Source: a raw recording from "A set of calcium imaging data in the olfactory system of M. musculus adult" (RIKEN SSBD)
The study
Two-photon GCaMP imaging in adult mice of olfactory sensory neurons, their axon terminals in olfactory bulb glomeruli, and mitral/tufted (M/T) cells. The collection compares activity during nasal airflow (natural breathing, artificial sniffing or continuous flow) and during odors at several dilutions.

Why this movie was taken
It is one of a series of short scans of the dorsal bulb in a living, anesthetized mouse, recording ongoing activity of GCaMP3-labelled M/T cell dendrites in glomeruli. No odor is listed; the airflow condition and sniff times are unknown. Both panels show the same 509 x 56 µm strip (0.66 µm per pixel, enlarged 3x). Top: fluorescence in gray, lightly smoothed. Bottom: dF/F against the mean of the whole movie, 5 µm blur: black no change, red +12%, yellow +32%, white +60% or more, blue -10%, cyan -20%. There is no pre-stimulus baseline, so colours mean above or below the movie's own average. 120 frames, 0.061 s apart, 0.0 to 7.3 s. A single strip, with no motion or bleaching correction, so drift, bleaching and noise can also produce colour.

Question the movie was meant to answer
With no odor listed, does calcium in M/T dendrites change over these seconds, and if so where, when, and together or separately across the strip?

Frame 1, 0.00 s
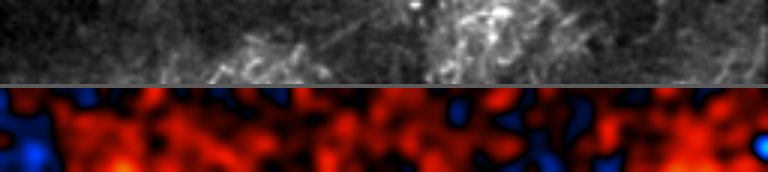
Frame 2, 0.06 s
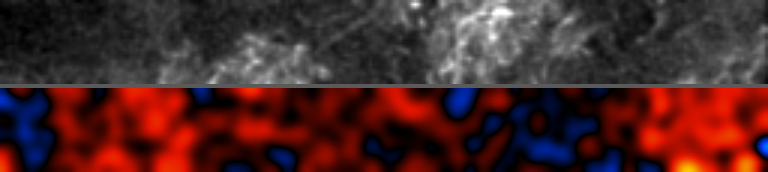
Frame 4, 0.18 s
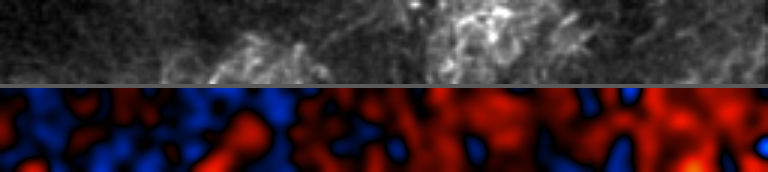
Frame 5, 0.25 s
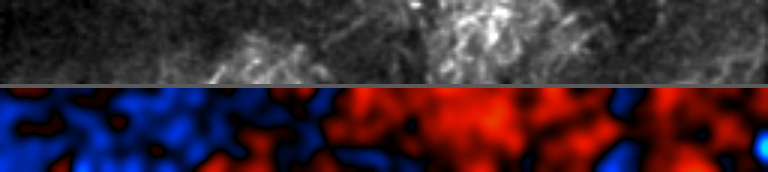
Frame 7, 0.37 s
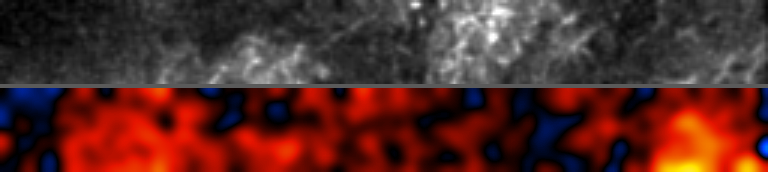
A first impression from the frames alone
A steady pulse of about 2.8 per second fills a dim glomerulus-sized domain but nearly spares the bright tuft between the pulsing regions. Seen: the domain alternates above and below average every 0.35 s throughout, usually within 5-9%, and the far flank pulses in step. The domain's border stays sharp at 0.37, 5.58 and 6.26 s. Known: airflow alone can drive sensory axons, and GCaMP3 can follow this rate at reduced amplitude. Inference: sniff-locked input to some glomeruli, including a sparsely labelled one. Against a simple focus change: the sharply outlined larger tuft should show it most, and lateral tissue movement is only about 0.1 µm. Axial motion and contamination from out-of-focus neuropil remain possible.

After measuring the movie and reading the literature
Some smell-relay patches pulse at breathing rhythm
In an anesthetized mouse with no odor listed, light from a calcium sensor in some patches of the smell-relay layer rises and falls about 2.8 times a second, probably in time with breathing, while a bright neighbouring patch shows no detectable pulse.

What could not be tested comes first: no breathing trace, airflow block, calcium-insensitive marker or axial-motion measure is available. The pulse is seen; its cause is inferred.

The olfactory bulb receives a rhythmic input with each breath, even without odor. The first reader's observation holds. A dim domain about 92 um wide pulses at 2.82 Hz by 5.6% above and below its mean, in 21 of 21 cycles even in the gray panel alone. The gap and right flank do so in 21 of 21 and the smaller tuft in 19 of 21; the bright larger tuft does so in 9 of 21, no better than chance. An artificial 5.6% pulse added to the larger tuft was recovered as 5.2%, so a similar pulse would not have been missed. One correction: the smaller tuft leads the domain by about 20 ms and the flank trails by about 17 ms.

The rate is not a scan artefact. Phase advances down the raster in 4 of 4 movies, at 64-88% of the no-flyback prediction, and the rate is unchanged at another frame time. Averaging and smoothing cannot create it.

Across four movies, 13 of 17 regions that I drew pulse, at 2.81-2.89 Hz. Movement is the main rival, and some evidence favours it. Sideways motion at the pulse rate is 0.04-0.09 um, more than pulsing brightness alone would fake, and regressing it out removes 44-60% of the pulse in movie 07, though only 5-15% in the four pulsing regions here. Against it, that motion acting on the mean image predicts at most 0.15% in any region, and the sharply structured larger tuft barely changes. Phases also differ: 6 of 9 non-reference regions are clearly neither in phase nor opposite, but only 3 of 9, in 2 of 4 movies, by more than 30 degrees. Multi-axis movement could produce some of this. In the dim domain the pulse scales with in-focus structure (11.6+-1.3%), against pure haze.

The best explanation is breathing-locked calcium, unequal between glomerulus-sized regions: about 85% for calcium as main source, 80% for breathing as clock. Sensory-axon origin, mechanosensation and the identity of the domain as one glomerulus are untested.

This is known biology. The nearest opened paper, PMC7378796, reports sniff-locking without odor in 90.2% of sensory-axon glomeruli and 67.5% of tufted cells under anesthesia. The likely source, Iwata et al. 2017, could not be opened, but a paper citing it describes glomerulus-specific airflow-driven M/T oscillations. What remains is a clean example, not a new finding.

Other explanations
1. Breathing-driven tissue movement as main cause, about 12%, higher for movie 07. For: x-shift at the pulse rate is 0.037-0.089 um, while pulsing brightness on a static image gives only 0.010-0.043 um, so some movement is probably real; regression removes up to 60% in movie 07; axial motion is unmeasured; movement along several axes with different timing, or movement mixed with calcium, could give phases other than 0 and 180 deg. Against: lateral shift predicts at most 0.15% in any region of any movie; the sharply structured larger tuft changes by about 1% or less.
2. Out-of-focus haze for the whole dim-domain pulse, about 10% (a source that may itself be calcium, so not exclusive). For: the region is dim. Against: gain follows in-focus detail. Haze may feed the gap signal.
3. Heartbeat, scan interference or aliasing, under 2%: raster slope and unchanged rate at another frame time.
4. Intrinsic theta bursting of external tufted cells as sole cause, about 5%. For: such bursting is established knowledge (reference seen). Against: one regular, shared rate in 4 of 4 movies. Not excluded without an airflow control.
5. Background odor carried by each breath, perhaps 30% as a contributor; untested.

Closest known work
Nearest opened: PMC7378796, two-photon GCaMP6f without odor: under anesthesia 90.2% of OSN glomeruli and, among M/T somata, 67.5% of tufted and 17.8% of mitral cells are sniff-locked. Same: breathing-rate calcium without odor. Differs: GCaMP6f, OSN terminals or somata, breathing measured. Left as new: nothing in principle; only this example in M/T dendrites with GCaMP3.
Iwata et al. 2017 (no PMC text found, not opened; described in PMC12506969, opened): glomerulus-specific M/T oscillations driven by airflow; same phenomenon and probably the same data.
PMC6597857 (opened): clean-air responses in 9.5% of superficial tufted cells and no mitral cells, with some suppression. Differs: slow artificial inhalation, somata.
PMC8059884 (opened): inhalation-linked glutamate onto M/T tufts with glomerulus-specific timing. Differs: mainly odor-evoked, glutamate sensor.
PMC3610170 (opened): M/T population activity modulated by breathing without odor. Differs: GCaMP2, mainly odor responses.
PMC13116878 (opened): uneven basal activity among glomeruli, partly airflow-driven. Differs: steady level, awake, no sniff phase.

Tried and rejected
Repeated frames and saturation. Display processing: the movie is a single optical strip, not a projection; smoothing, enlargement and division by the movie mean cannot create a 2.8 Hz rhythm, and the gray panel shows it without the dF/F step. The 5 um blur and the mean-normalization do set edge width and apparent percent, and detector offset makes percentages in dim areas uncertain. The frames supplied as stills were an excerpt; all 120 were used here. Aliasing or scan interference. Uniform gain flicker: larger tuft and left edge flat. Lateral shift as sole cause, though it leaves a real reservation for movie 07. Pure haze. Waveform shape not interpreted: second harmonic is 0.1-0.2 of the first in strong regions. Artificial versus natural breathing could not be decided.

